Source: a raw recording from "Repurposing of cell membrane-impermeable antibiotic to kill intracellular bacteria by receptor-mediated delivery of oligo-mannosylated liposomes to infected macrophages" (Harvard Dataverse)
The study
The authors inject DiD-labelled, gentamicin-containing liposomes, with or without oligomeric mannose ligands, into the hindbrain ventricle of Tg(mpeg1:Gal4-FF);Tg(UAS-E1b:nfsB.mCherry) zebrafish larvae at about 48 h post-fertilisation. Seven larvae were filmed: three control, four mannosylated.

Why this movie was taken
It is one recording of that set, control fish 2, given 1 nL of liposomes without surface sugar; no infection is described. The larva is alive, in agarose with tricaine and PTU; head and yolk region, fluorescence stereomicroscope. Magenta: mCherry in macrophages. Green: DiD (liposomes). Both have background haze, and diffuse ventricular DiD glow also appears in magenta (inferred bleed-through), so white alone does not prove uptake. 144 frames, 10 min apart, 0 to 23 h 50 min; frame one is 1 h 20 min (archive) or 120 min (paper) after injection. 2.58 µm per pixel, fixed contrast, no bleaching correction. Each frame is one automatically chosen best-focus plane of 10 over 486 µm, so cells can blur, appear or vanish through focus alone. Inferred artefacts: slight shift at 5 h 20 min, progressive blur from about 18 h, jump and refocus at about 22 h 40 min; black alignment borders. The paper analysed 18 h.

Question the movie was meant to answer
Where are the liposome label and the macrophages over the day after injection, and does their distribution or overlap change?

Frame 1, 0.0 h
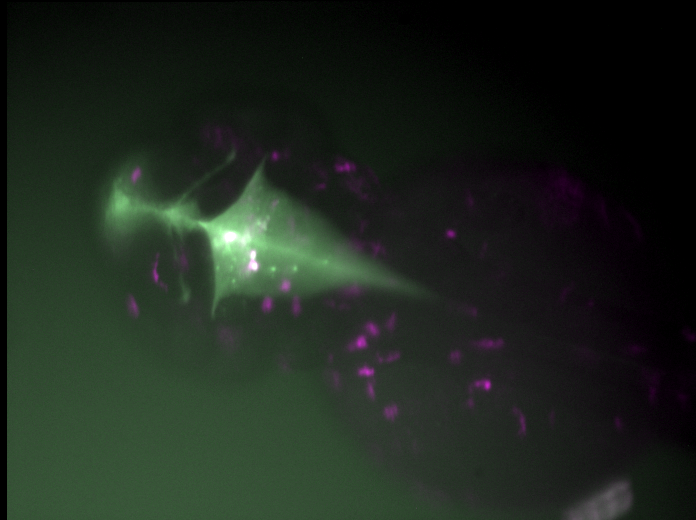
The brain ventricles of this roughly two-day-old larva form a connected, fluid-filled cavity lined by neuroepithelium, and the DiD-labelled liposomes injected into the hindbrain have already spread through it. DiD fills the kite-shaped hindbrain ventricle with its pointed lateral recesses, tapers toward the spinal cord, and continues forward through the narrow midbrain-hindbrain constriction into the midbrain and forebrain ventricles. Thin side branches probably mark recesses beneath the optic tectum. The dark tissue beside them shows little label, so the epithelium appears to be containing most of it.

Macrophages, reported by mCherry, are the professional phagocytes here. At this age they are known to patrol the yolk and head tissue and to enter the brain, where some become microglia. Here they are scattered over the yolk and around the head, some elongated as if crawling, with several along the hindbrain ventricle's margin.

A few compact bodies within the ventricle carry intense signal in both channels. They may be macrophages that took up liposomes before filming began, but bright DiD aggregates bleeding through would look similar. Smaller DiD-only puncta are probably liposome clumps or label on other cells. Without mannose ligands, this fish tests baseline: whether macrophages gather at the liposomes and acquire DiD, and how long the label stays.

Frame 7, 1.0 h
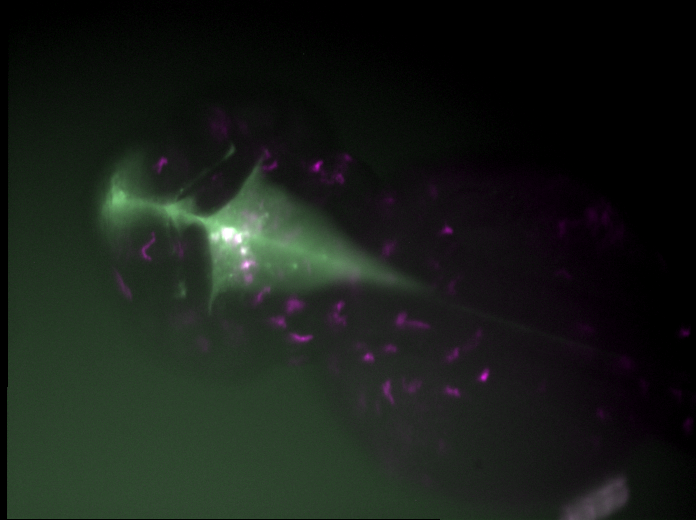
Macrophages are patrolling actively, and some are moving toward the liposome-filled hindbrain. Several leave the front of the yolk and collect between yolk and hindbrain, one crawling as a long, bent cell. At the ventricle's margin, at least one macrophage appears to advance over the DiD-filled area until it lies against the compact double-signal bodies, with a second close behind. At 10-minute steps, identities are probable rather than certain, and one focal plane cannot show whether they entered the fluid or crossed its roof.

The movement is not confined to the hindbrain. A macrophage beside the midbrain extends and retracts branches while creeping about 50 µm toward the brain midline, a slow, probing advance rather than surveillance in place. One near the forebrain moves away from the ventricle.

The double-signal bodies rearrange from a tight pair into a short chain. This favours at least some being motile macrophages carrying DiD, though drifting aggregates or focus could contribute. Diffuse DiD still fills the ventricles with no obvious loss, so any uptake so far involves only a small share. The approach could reflect attraction to liposomes, the injection wound, or normal brain colonisation.

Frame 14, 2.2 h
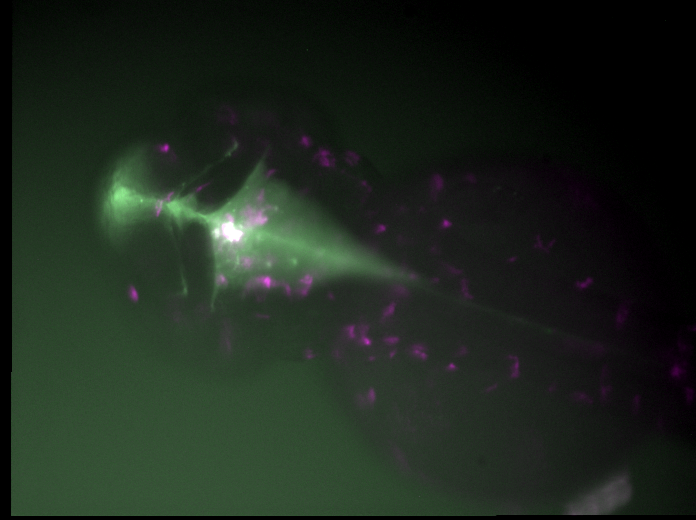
Macrophages are now gathering at the hindbrain ventricle. Those between yolk and hindbrain extend into long crawling shapes, reach the ventricle's edge by about 1.3 h, and then spread into a row overlapping the DiD margin. They mostly remain there, so the neuroepithelium may be slowing their entry, or they may be crawling over its outer surface. More mCherry cells also appear over the front of the ventricle, though focus could reveal some of them.

The chain of double-signal bodies draws into one compact, saturated mass by 1.7 h and stays together. Macrophages clustering around captured liposomes is the likely explanation, but clumping DiD aggregates remain possible, and saturation prevents counting cells or measuring uptake.

The midbrain macrophage keeps crawling inward, reaches the midbrain ventricle by 1.7 h and lies across the midline by 2.2 h as a long, thin cell that is passing through or over the cavity. Movement toward brain tissue thus extends beyond the hindbrain, as expected when yolk macrophages seed the brain at this age (PMC6451432).

Diffuse hindbrain DiD has fallen by roughly a sixth while forebrain DiD has risen by about a quarter. Uniform bleaching cannot do both; redistribution or a small change in depth could.

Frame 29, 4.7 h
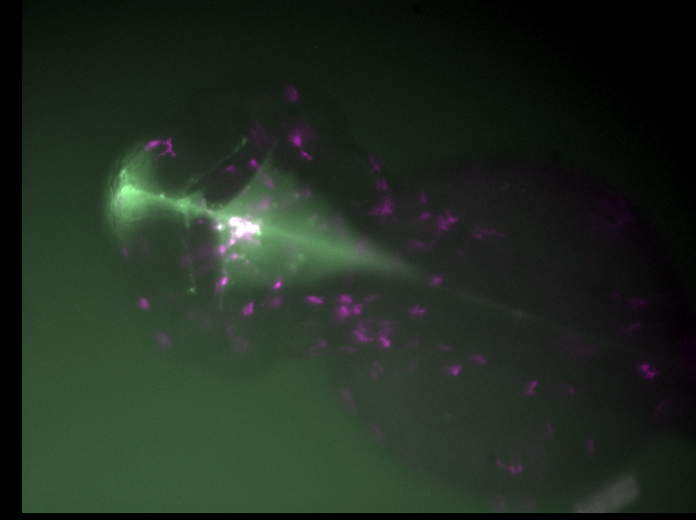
Macrophages are redistributing around the hindbrain ventricle rather than simply accumulating. The row along its yolk-side margin breaks up from about 3.0 h, leaving few cells there by 4.7 h, while others now line the front wall, from the double-signal mass toward the lateral recess. Some may have crawled along the neuroepithelium, but their tracks cannot be linked securely. This weakens my idea that the row was waiting to enter.

The saturated mass holds until about 3.8 h, then resolves into separate lobes and a trailing chain. Macrophages carrying DiD may be dispersing, although a sharper focal plane could produce much of this change.

The macrophage crossing the midbrain clears the midline by about 3.0 h, passes the root of the opposite tectal branch, moves out over that tectum, and by 4.5 h branches beside a macrophage already at the forebrain rim. It has migrated nearly 0.3 mm since the start, about 1 µm per minute, from one side of the brain to the other. Another macrophage, on the side it left, stretches and shortens almost in place, consistent with surveillance.

Diffuse hindbrain DiD is now about 70% of its starting level, while the forebrain stays about a quarter above its own. Label is being lost or moved from the hindbrain faster than uniform bleaching would explain.

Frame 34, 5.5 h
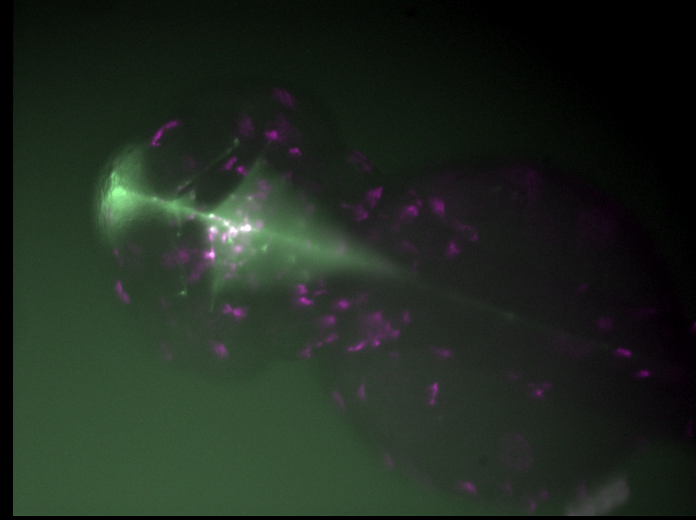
Macrophages keep circulating around the hindbrain ventricle, and not all of those reaching it stay. One elongated macrophage outside the ventricle probably skirts its margin toward the head and meets another there by 5.0-5.2 h. The two remain close together at 5.5 h, so contact between macrophages may hold cells here as much as the liposomes do.

The double-signal mass opens into a beaded line along the midline, surrounded by smaller bodies over the front of the ventricle. The sequence is uneven, with the mass compact again at 5.0 h. DiD-carrying macrophages rearranging fits this, but changing focus could contribute, so I cannot infer that the label is being carried away. Macrophages still line the front wall, where one body now carries signal in both channels. Its mCherry is about twice what DiD bleed-through would give, so a macrophage is holding or touching label there.

At the forebrain rim, the branched macrophage that crossed the brain touches its neighbour by 5.2 h. By 5.5 h a single long, crawling outline remains slightly away from the rim, so the two may be joined end to end, or one has left the focal plane. Hindbrain DiD has slipped to about two thirds of its starting level, while forebrain DiD has risen further.

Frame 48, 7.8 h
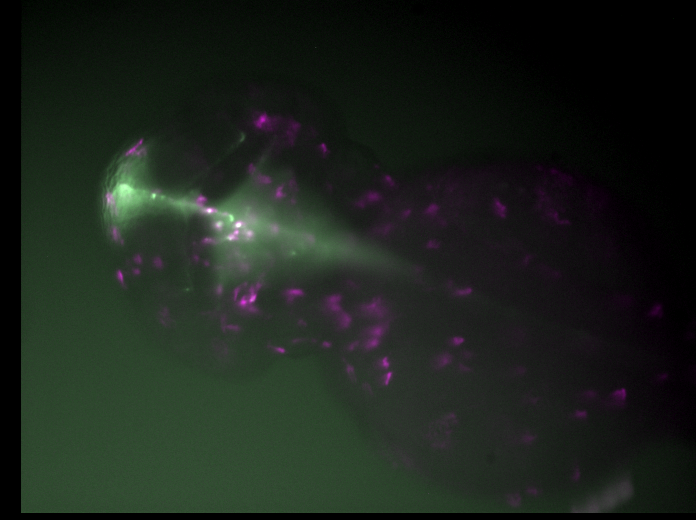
A macrophage carrying liposome label very probably crawls along the hindbrain's front wall. The double-signal body I flagged there advances steadily toward the lateral recess, covering about 110 µm to reach its outer end by 7.0 h beside other macrophages. Throughout the trip its mCherry stays about twice what DiD bleed-through would produce, while DiD-only puncta in the tectal branches show no such excess. The two signals therefore travel together on one cell, though this resolution cannot show whether the label lies inside it. A compact macrophage group occupies this area by 7.5-7.8 h, but I cannot tell whether the labelled cell joined it.

Traffic also runs inward: an elongated macrophage on the same wall appears to reach the midline bodies by 7.5 h. Those bodies become smaller, separate and less saturated, consistent with dispersal, although focus may contribute.

The pair outside the ventricle parts by 6.3 h, one cell probably moving back to the ventricle's edge, which weakens my suggestion that contact held them. A forebrain-rim macrophage rounds up, then flattens along the DiD-filled rim, still surveying.

Diffuse hindbrain DiD has dropped to a little over half its starting level, while forebrain DiD is about 40% above its own. This is uneven loss or redistribution, not simple bleaching, though it does not show that macrophages removed the label.

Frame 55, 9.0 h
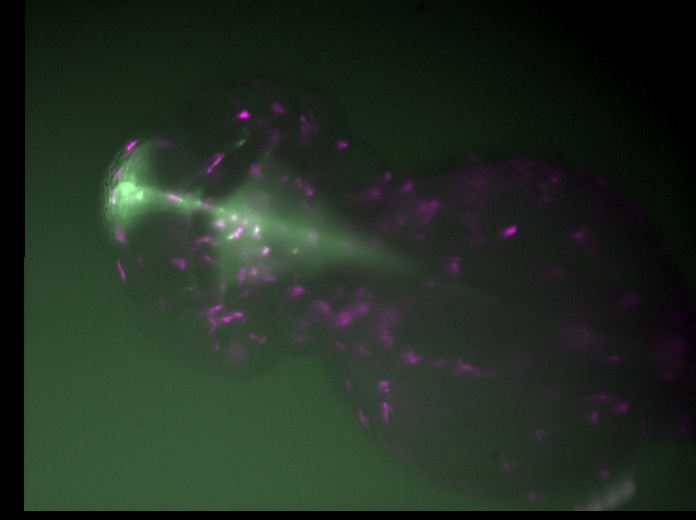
Macrophages near the liposomes continue to exchange places, and the compact group at the hindbrain's lateral recess proves temporary. It loosens from 8.2 h into a string of crawling cells between the ventricle and the side of the head. By 9.0 h a loose cluster of elongated cells lies outside the recess, while a few others overlap the ventricle's lateral part.

One double-signal body edges away from the midline group until about 8.3 h, then nearly stops. Meanwhile a DiD-only punctum farther back stays put, so fluid flow is an unlikely cause. The moving body also has mCherry well above bleed-through, which the stationary punctum lacks, so it is probably a crawling macrophage with label on or inside it. The remaining bodies rearrange over the front of the ventricle without dispersing completely.

At the midbrain-hindbrain constriction, a macrophage stretches, then rounds up. Two cells are distinguishable by 8.8 h; probably one then elongates along the midline while the other enters the tectal side branch, perhaps guided by tissue boundaries or beginning normal brain colonisation. Diffuse DiD persists, but the hindbrain now holds only about half its starting signal while the forebrain remains well above its own.

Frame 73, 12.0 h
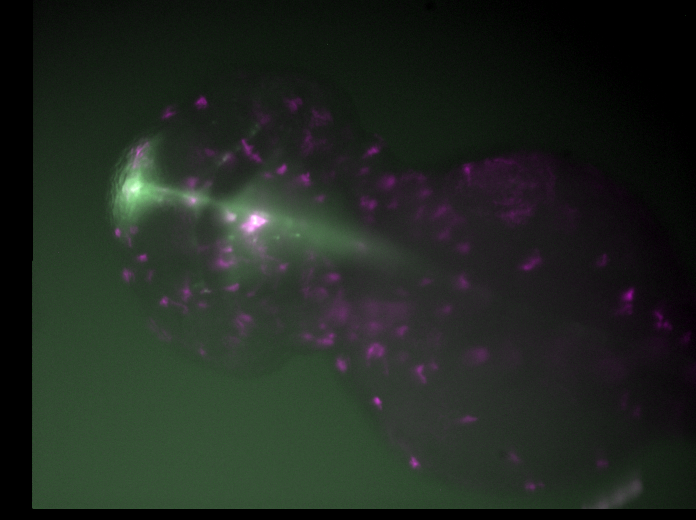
Macrophages carrying liposome label probably regroup, so the earlier loosening of the midline cluster looks reversible. The double-signal bodies are still separate at 9.5 h, but most draw into a compact mass by 10.0 h. One body remains behind it and is no longer distinct by 10.5 h, perhaps having joined. The mass then persists to 12.0 h, changing outline, with smaller bodies at its front. Its signal is far less saturated than in the first hours, and much of its mCherry exceeds bleed-through, so it contains macrophages and not only clumped liposomes. Focus still contributes to its outline.

Outside the lateral recess, the loose macrophage cluster disperses into scattered cells by 10.5 h, so the label is not holding macrophages there. The cell in the tectal branch crawls along it, stretching out and covering about 90 µm between 9.3 and 9.8 h to reach the outer end. A rounded macrophage, probably the same one, sits at that end by 10.5-11.0 h, beside DiD puncta along the branch. The branch seems to act as a path, but whether the cell lies inside the brain is unproven.

Diffuse hindbrain DiD is below half its starting level, and forebrain DiD has begun to ease from its peak. Redistribution or slow loss is likely in the hindbrain; bleaching could now contribute to both.

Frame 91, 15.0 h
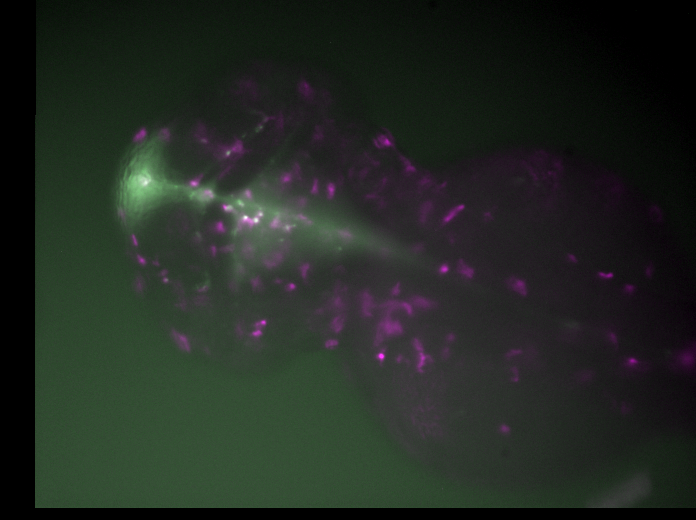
The macrophages of the midline cluster probably separate again, into a loose string much like the earlier one. The saturated mass opens into lobes by 12.5 h, becomes distinguishable bodies at 13.0-13.5 h, and is a loose string of small bodies by 14.0-15.0 h. Several bodies at 13.5-14.0 h have double-signal cores beside mCherry-rich parts. Pure DiD bleed-through should track DiD, so this favours macrophages holding or touching compact label, probably in phagosomes, although resolution and focus cannot prove internalisation. The smaller, dimmer bodies do not establish digestion.

Other macrophages gather at the front of the yolk, forming a conspicuous group by 13.5-14.0 h that is looser at 15.0 h. No clear stream from it enters the hindbrain, so local patrol is as plausible as recruitment.

A line of DiD puncta persists along the tectal branch, suggesting label held at a tissue boundary. Diffuse hindbrain DiD falls further, to rather more than a third of its starting level, and forebrain DiD also drops back to near its own. With both now declining, bleaching or slow loss from the whole ventricle can account for more of the change.

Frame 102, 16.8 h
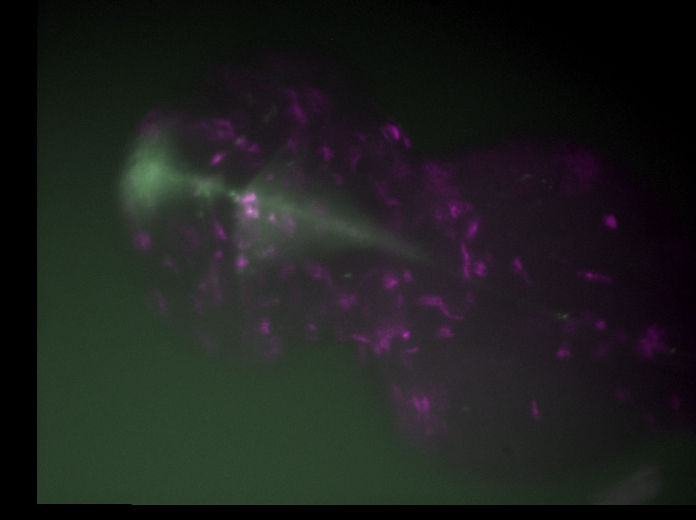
The macrophages of the midline group, probably carrying liposome label, draw together again, so this separation too was reversible. The double-signal bodies stay distinct through 16.2 h, then form a short column and, by 16.8 h, a small compact group at the front tip of the hindbrain ventricle. A macrophage at the midbrain-hindbrain constriction is beside this group by 16.5 h and probably joins it, suggesting exchange along the midline. Another mCherry-rich body shifts outward from 16.2 h and appears to reach the front wall by 16.8 h, so not every cell converges.

Along the tectal branch, macrophages stretch out by 15.7 h, then shorten or become hard to follow, consistent with crawling along a tissue boundary.

The regrouped bodies are less saturated and the forebrain DiD is dimmer, but fine texture there and the tectal puncta also fade. A changing focal plane is the simplest explanation, so neither digestion nor clearance is shown.

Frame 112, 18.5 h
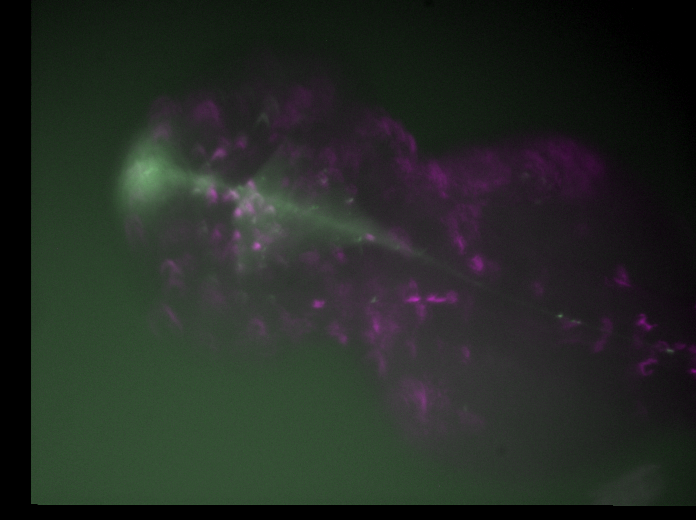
The macrophages and DiD-bearing bodies at the front of the hindbrain ventricle spread out again, so the latest regrouping was brief. The group is still compact at 17.3 h, then extends along the front wall by 17.7-18.0 h. By 18.5 h many small bodies, several mCherry-rich, occupy the front of the ventricle and the midbrain-hindbrain constriction. Crawling apart is likely, but some may have been brought into focus.

Behind the hindbrain, a macrophage probably visits a DiD punctum. An mCherry cell nears it by 17.2 h, lies stretched across it at 17.5 h, stays beside it until 18.2 h, and has moved off tailward by 18.5 h. The punctum stays put. A second DiD spot becomes visible beside the cell from 17.7 h and remains when it leaves, so the macrophage may have drawn out part of the deposit, or a sharper plane may have revealed a neighbour. Either way, the visit did not visibly clear the label.

These puncta lie on a thin line continuing from the ventricle's tapered end, probably the spinal central canal. It becomes clear from 17.7 h as the yolk macrophages blur, so a changed focal plane explains this better than new DiD spread. Ventricular DiD persists, but the hindbrain signal is only about a quarter of its starting level.

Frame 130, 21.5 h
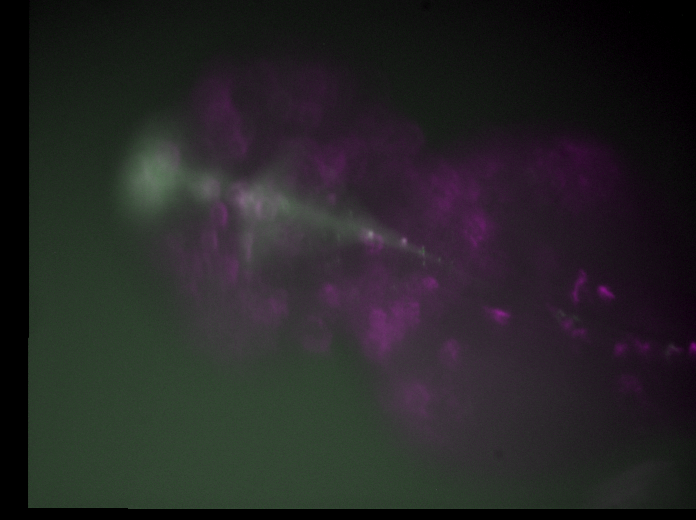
Macrophages bearing liposome label probably move through the tapering rear of the hindbrain ventricle. One compact double-signal body crosses from one side of the taper and runs about 180 µm tailward between 19.3 and 20.5 h, passing DiD puncta that hardly move. Its mCherry, relative to DiD, is nearly twice that of those puncta, so a crawling labelled macrophage fits better than drift in the fluid.

A second, larger mCherry body stands out there at 19.0-19.5 h, already with some DiD, then shifts tailward until it coincides with a stationary DiD punctum by 20.5 h. Their signals separate partly at 21.0 h and overlap again at 21.5 h, so contact or alignment in depth is as likely as uptake.

Outside the hindbrain, an elongated macrophage rounds up by 19.5 h, then stretches again and travels tailward, a pause consistent with reorientation during patrol. Other macrophages keep changing shape along the trunk, and DiD puncta remain near them, so nearby phagocytes have not visibly cleared all the label.

At the front of the ventricle, the labelled bodies briefly compact at 19.0 h and loosen by 19.5 h. Progressive defocus then hides them. The broad mCherry patches over head and yolk are blurred cells, not new recruitment, and the dimmer forebrain DiD cannot demonstrate clearance.

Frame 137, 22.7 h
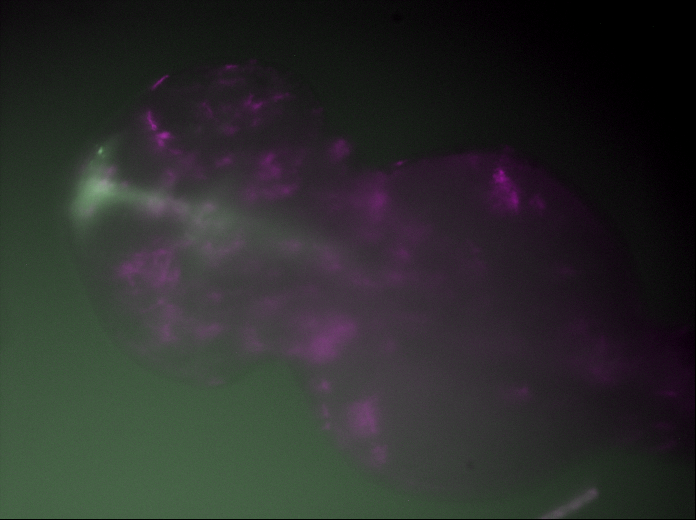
Macrophages behind the hindbrain keep patrolling, in more than one direction. One compact cell between the yolk and the hindbrain's tapered end moves headward until about 22.3 h, then nearly stops. Two elongated macrophages farther back separate by 21.8 h. DiD deposits along the ventricle's tapered end persist to 22.5 h, so this traffic does not visibly clear them, and the contact I described there gains no firm evidence of uptake.

At 22.7 h the larva's position and the focal plane jump, exposing a different population: elongated and branched macrophages around the eye and across the head, probably patrolling residents hidden by the earlier blur rather than sudden recruits. The forebrain's front edge is again well defined, with bright DiD behind it and a sharp punctum at its margin. Substantial label therefore remains there about a day after injection, and defocus probably caused part of its earlier dimming. The now-blurred hindbrain cannot show whether its deposits or labelled bodies have changed.

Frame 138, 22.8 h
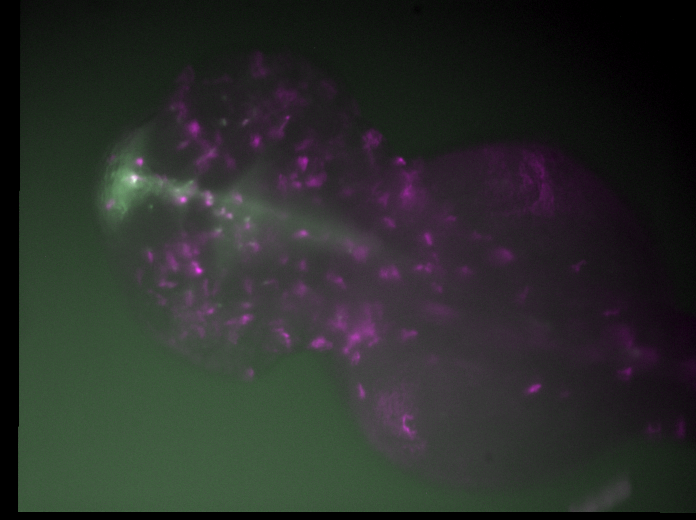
The macrophages are widely spread through the head near the end of recording, with many close to the brain midline. The broad mCherry patches seen ten minutes ago resolve into separate compact and elongated cells on both sides of the head. So many appearing at once, together with a shift of the larva, means refocusing rather than recruitment.

Along the midline, from the forebrain ventricle back toward the hindbrain, small mCherry-rich bodies sit beside or partly overlap DiD puncta. Their offset signals are not what bleed-through alone would give, so macrophages probably touch or hold liposome label here, though internalisation is unresolved. Many other macrophages show no obvious DiD, and a few puncta have no visible mCherry partner, so the association is partial.

The forebrain ventricle keeps textured, bright DiD, at roughly four fifths of its starting level, and one intense double-signal body. The hindbrain retains only a fainter, tapering glow, about one fifth of its starting level. Blur spreads light but should remove little of the total, so most of this difference reflects uneven loss, bleaching or redistribution.

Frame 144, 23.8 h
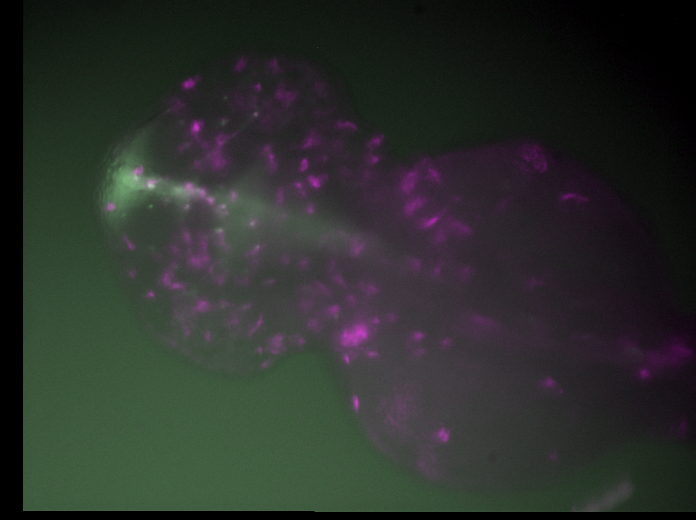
Macrophages stay gathered at the junction of head and yolk on one side of the larva, outside the liposome-filled ventricles. Separate cells already cluster there as the hour begins, at the front of the yolk where macrophages also gathered at 13.5-14.0 h. The group looks like a dense patch by 23.3 h, sends out elongated edges at 23.5 h and is more compact by 23.8 h. It therefore tightens rather than newly forming; changing focus exaggerates this, and the trigger is unknown. With little DiD evident there, contact between macrophages or normal patrol fits better than attraction to captured liposomes.

Near the label, macrophages are steadier. One mCherry body in the hindbrain's tapering rear barely moves all hour, and small bodies still line the midline beside DiD puncta. Their brief brightening at 23.5 h is focal, not new uptake. The intense forebrain double-signal body gives way to an mCherry body beside a DiD punctum, so either contact loosened or focus changed.

Overall, ventricular DiD persists to the end, but unevenly: about a fifth of the starting signal in the hindbrain and about four fifths in the forebrain. Overlap with macrophages remains partial and changeable, without demonstrated internalisation or sustained whole-population convergence, and the hindbrain loss cannot be assigned to macrophages.

